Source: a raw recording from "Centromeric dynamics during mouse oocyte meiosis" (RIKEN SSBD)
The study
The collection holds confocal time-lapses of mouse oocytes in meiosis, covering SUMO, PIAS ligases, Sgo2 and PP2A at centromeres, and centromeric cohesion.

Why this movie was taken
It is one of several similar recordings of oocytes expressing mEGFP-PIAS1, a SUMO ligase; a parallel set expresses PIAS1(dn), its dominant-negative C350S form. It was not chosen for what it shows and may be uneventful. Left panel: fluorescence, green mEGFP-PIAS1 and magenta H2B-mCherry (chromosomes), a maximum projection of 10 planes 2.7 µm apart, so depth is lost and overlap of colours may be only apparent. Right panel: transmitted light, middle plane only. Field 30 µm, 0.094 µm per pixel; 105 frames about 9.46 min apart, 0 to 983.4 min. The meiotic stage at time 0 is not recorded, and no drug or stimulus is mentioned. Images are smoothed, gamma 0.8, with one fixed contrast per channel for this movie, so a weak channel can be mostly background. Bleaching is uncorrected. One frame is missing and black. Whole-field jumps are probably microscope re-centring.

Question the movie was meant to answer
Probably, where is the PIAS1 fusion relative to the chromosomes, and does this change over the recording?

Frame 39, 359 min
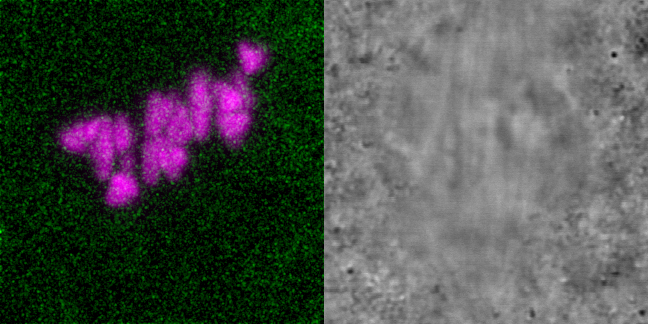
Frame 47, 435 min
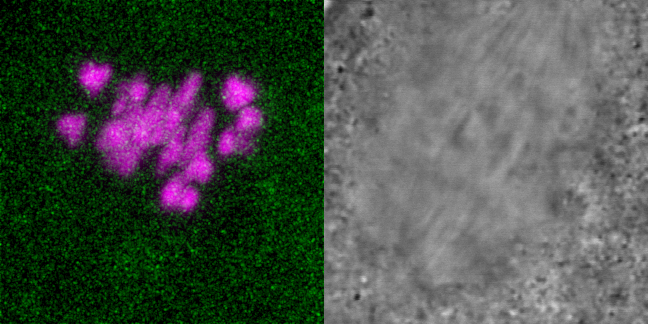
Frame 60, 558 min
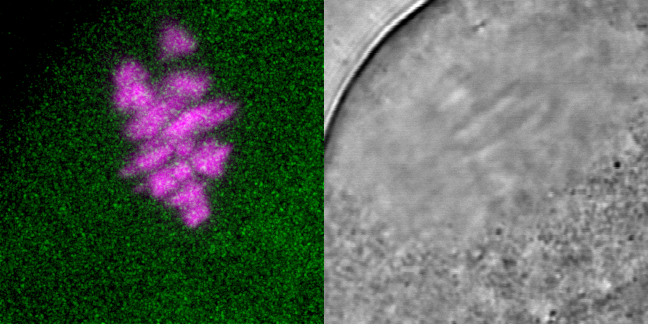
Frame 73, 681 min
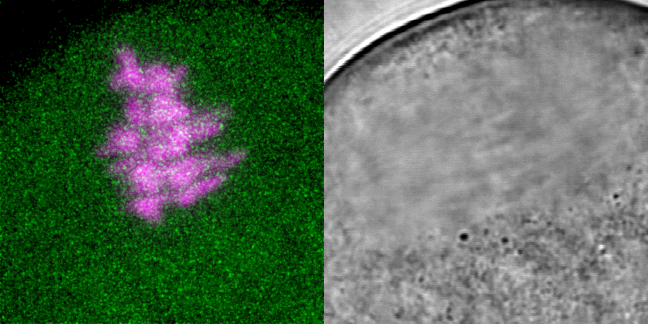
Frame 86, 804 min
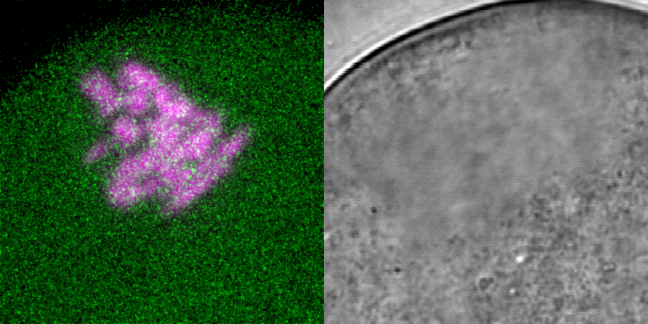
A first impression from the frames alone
PIAS1 returns to condensed bivalents hours after being expelled, and the excess keeps growing. No excess is seen soon after breakdown. It is measurable by about 312-359 min, clear at 558 min (about 1.5 times the spindle area), and about 1.6-1.7 times late on, coating whole bivalents. H2B-mCherry was already bright when the excess was small, arguing against bleed-through. Two C350S sister oocytes lacked the excess. Inference: chromosome retention may depend on ligase activity or on SUMO targets that build up, rather than only on protein supply.

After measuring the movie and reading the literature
Tagged PIAS1 builds up slowly on oocyte chromosomes
In 3 of 3 mouse egg cells the tagged SUMO ligase PIAS1 is already faintly present on chromosomes in the first frames tested after the nucleus breaks down and then builds up over hours, largely as more of it accumulates in the cell, while 3 of 3 cells with a C350S mutant version show no sustained build-up.

Untested first: these movies carry no SUMO signal, no mEGFP-alone control and no raw z-stacks, and the source article could not be opened. Nothing here tests ligase activity or SUMO targets as the cause.

In the intact nucleus wild-type mEGFP-PIAS1 follows chromatin; at nuclear breakdown most of it disperses. The first reader proposed that it leaves the bivalents for hours, returns, and then binds ever more strongly.

The build-up is real in 3 of 3 wild-type oocytes. The absence is not: a small excess over the surroundings is already measurable at 100-150 min in 3 of 3, though in L6 only in 80% of frames. The dark display hid it, because most surrounding pixels there are clipped to black. 'Weak, then stronger' fits; 'expelled, then returning' does not.

What drives the growth? In L14 a nine-fold rise splits into 4.3-fold more surrounding protein, 1.5-fold brighter H2B and 1.4-fold left over; L6 is similar. The remainder is small, its start lies near a trough, and L6 late is hardly above its own 250-310 min value. Maximum projection, depth and clipping could produce it. In L8, the one wild-type oocyte seen to divide, the excess outruns supply and H2B by 2.5-fold before anaphase, and rising partition is clearly preferred. So growing affinity is clear in 1 of 3, weak in 1 and unneeded in 1. After anaphase I L8 shows bright foci and threads.

No C350S oocyte of three shows a sustained excess: windows after breakdown lie at 0.74-1.02, except one of 1.21 in L18, with chromosomes partly at the field edge. Using pixel noise as a rough gain, matched wild-type values are 1.20-1.57. The low end, L8, overlaps that exceptional L18 window, so the contrast is consistent but not wide at low expression. Bleed-through is unlikely: it fits worst in 3 of 3. The mutant already looks diffuse in the intact nucleus in 3 of 3, so its defect is in chromatin association generally. Lost catalysis and a damaged SP-RING cannot be told apart.

The source is very probably Ding et al. 2018, cited in PMC12436617; file names put both constructs in Figure S2C, so the localisation contrast is probably shown there. The nearest opened work, PMC5222697, has a PIAS ligase joining worm oocyte bivalents at nuclear breakdown. What may be left is a slow, largely supply-driven loading curve in mouse meiosis I, with a possible pre-anaphase affinity rise resting on one oocyte.

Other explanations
1. Supply at fixed affinity as the full account (about 30% for L14 and L6, under 10% for L8). For: L6 BIC tie; L6 normalised excess late (0.93) close to 250-310 min (0.84). Against: L8 BIC gap of about 74.
2. Projection and optics produce the remaining 1.4x in L14 and L6 (about 50%). Maximum projection over 10 planes merges stacked chromosomes, favours bright structures and raises noise; spindle movement toward the surface changes depth. H2B scaling corrects this only partly, as H2B is itself being synthesised. L8's remainder is large with H2B up only 1.18x.
3. Clipping: makes early ratios meaningless and can create a false trough or rise in partition (about 25% for L14 and L6). It does not by itself put core above ring; mutants with 10-40% zero pixels show no such excess.
4. mCherry bleed-through (under 5%): bleed-only fits worst in 3 of 3 and mutants with similar displayed H2B show none; but H2B display scale is per movie, and exclusion of the mutant from chromatin could mask a little.
5. C350S damages the SP-RING fold or partner binding (about 45%) versus loss of catalysis with SUMO-dependent retention (about 35%): not separable here.
6. Unphysiological late meiosis: no anaphase was seen in the L14 and L6 sheets viewed, so late values in 2 of 3 may reflect arrest or overexpression. It does not explain L8 before anaphase.

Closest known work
Nearest opened: PMC5222697 (passages): C. elegans oocytes; the PIAS ligase GEI-17 joins the mid-bivalent ring at nuclear envelope breakdown, and SUMO conjugation and binding stabilise the ring as a feed-forward cycle. Same: PIAS on meiotic bivalents from breakdown. Differs: a ring between homologues, another species.
PMC4268692 (opened, passages): C. elegans embryos; GEI-17 on the metaphase plate, chromatin SUMO conjugates rising in metaphase and falling in anaphase. Differs: mitosis, holocentric, fast.
PMC12436617 (opened, passages): cites Ding 2018 for post-anaphase SUMO/PIAS in oocytes; no PIAS1 loading curve in the passages read.
PMC3474960 (opened, passages; review): PIASy at kinetochores through its N-terminus and Rod/Zw10; PIAS3 at unattached kinetochores. Other family members, mitosis.
PMC8206635 (opened, passages; review): SUMO2/3 at mouse oocyte centromeres in MI and MII; SUMO, not PIAS1.
PMC11496499 (opened, passages): Aurora-B/SUMO-2/3 colocalisation in mouse oocytes.
PMC7617652, PMC9656630 (opened): no SUMO passage found of use.
PMC4049815, PMC4616058, PMC6679583: search abstracts only, not opened.
Left as possibly new: the time course of PIAS1 on mouse meiosis I bivalents split into supply and partition, subject to the unread source.

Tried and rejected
- Raw early core/ring ratio as affinity: rejected because of clipping.
- Upper-quantile differences: excess still present early in 3 of 3.
- Noise intercept as black-level estimate: inconsistent between movies; replaced by a bound from the ring just after breakdown.
- Unbounded constant-affinity fits need offsets of -0.02 to -0.06, larger than the early ring signal. With the bound they remain tied in L6.
- Noise-based gain is approximate (smoothing, maximum projection; few tiles in L29, where slope 0.041 and median 0.029 disagree).
- Late L8 (after about 760 min) and late L24 (after about 700 min) windows mostly measure one bright mass at the oocyte edge, probably the polar body, so they do not test oocyte chromosomes.
- Not run or not available: mEGFP alone, endogenous staining, raw z-stacks; L17 and L28 not opened.

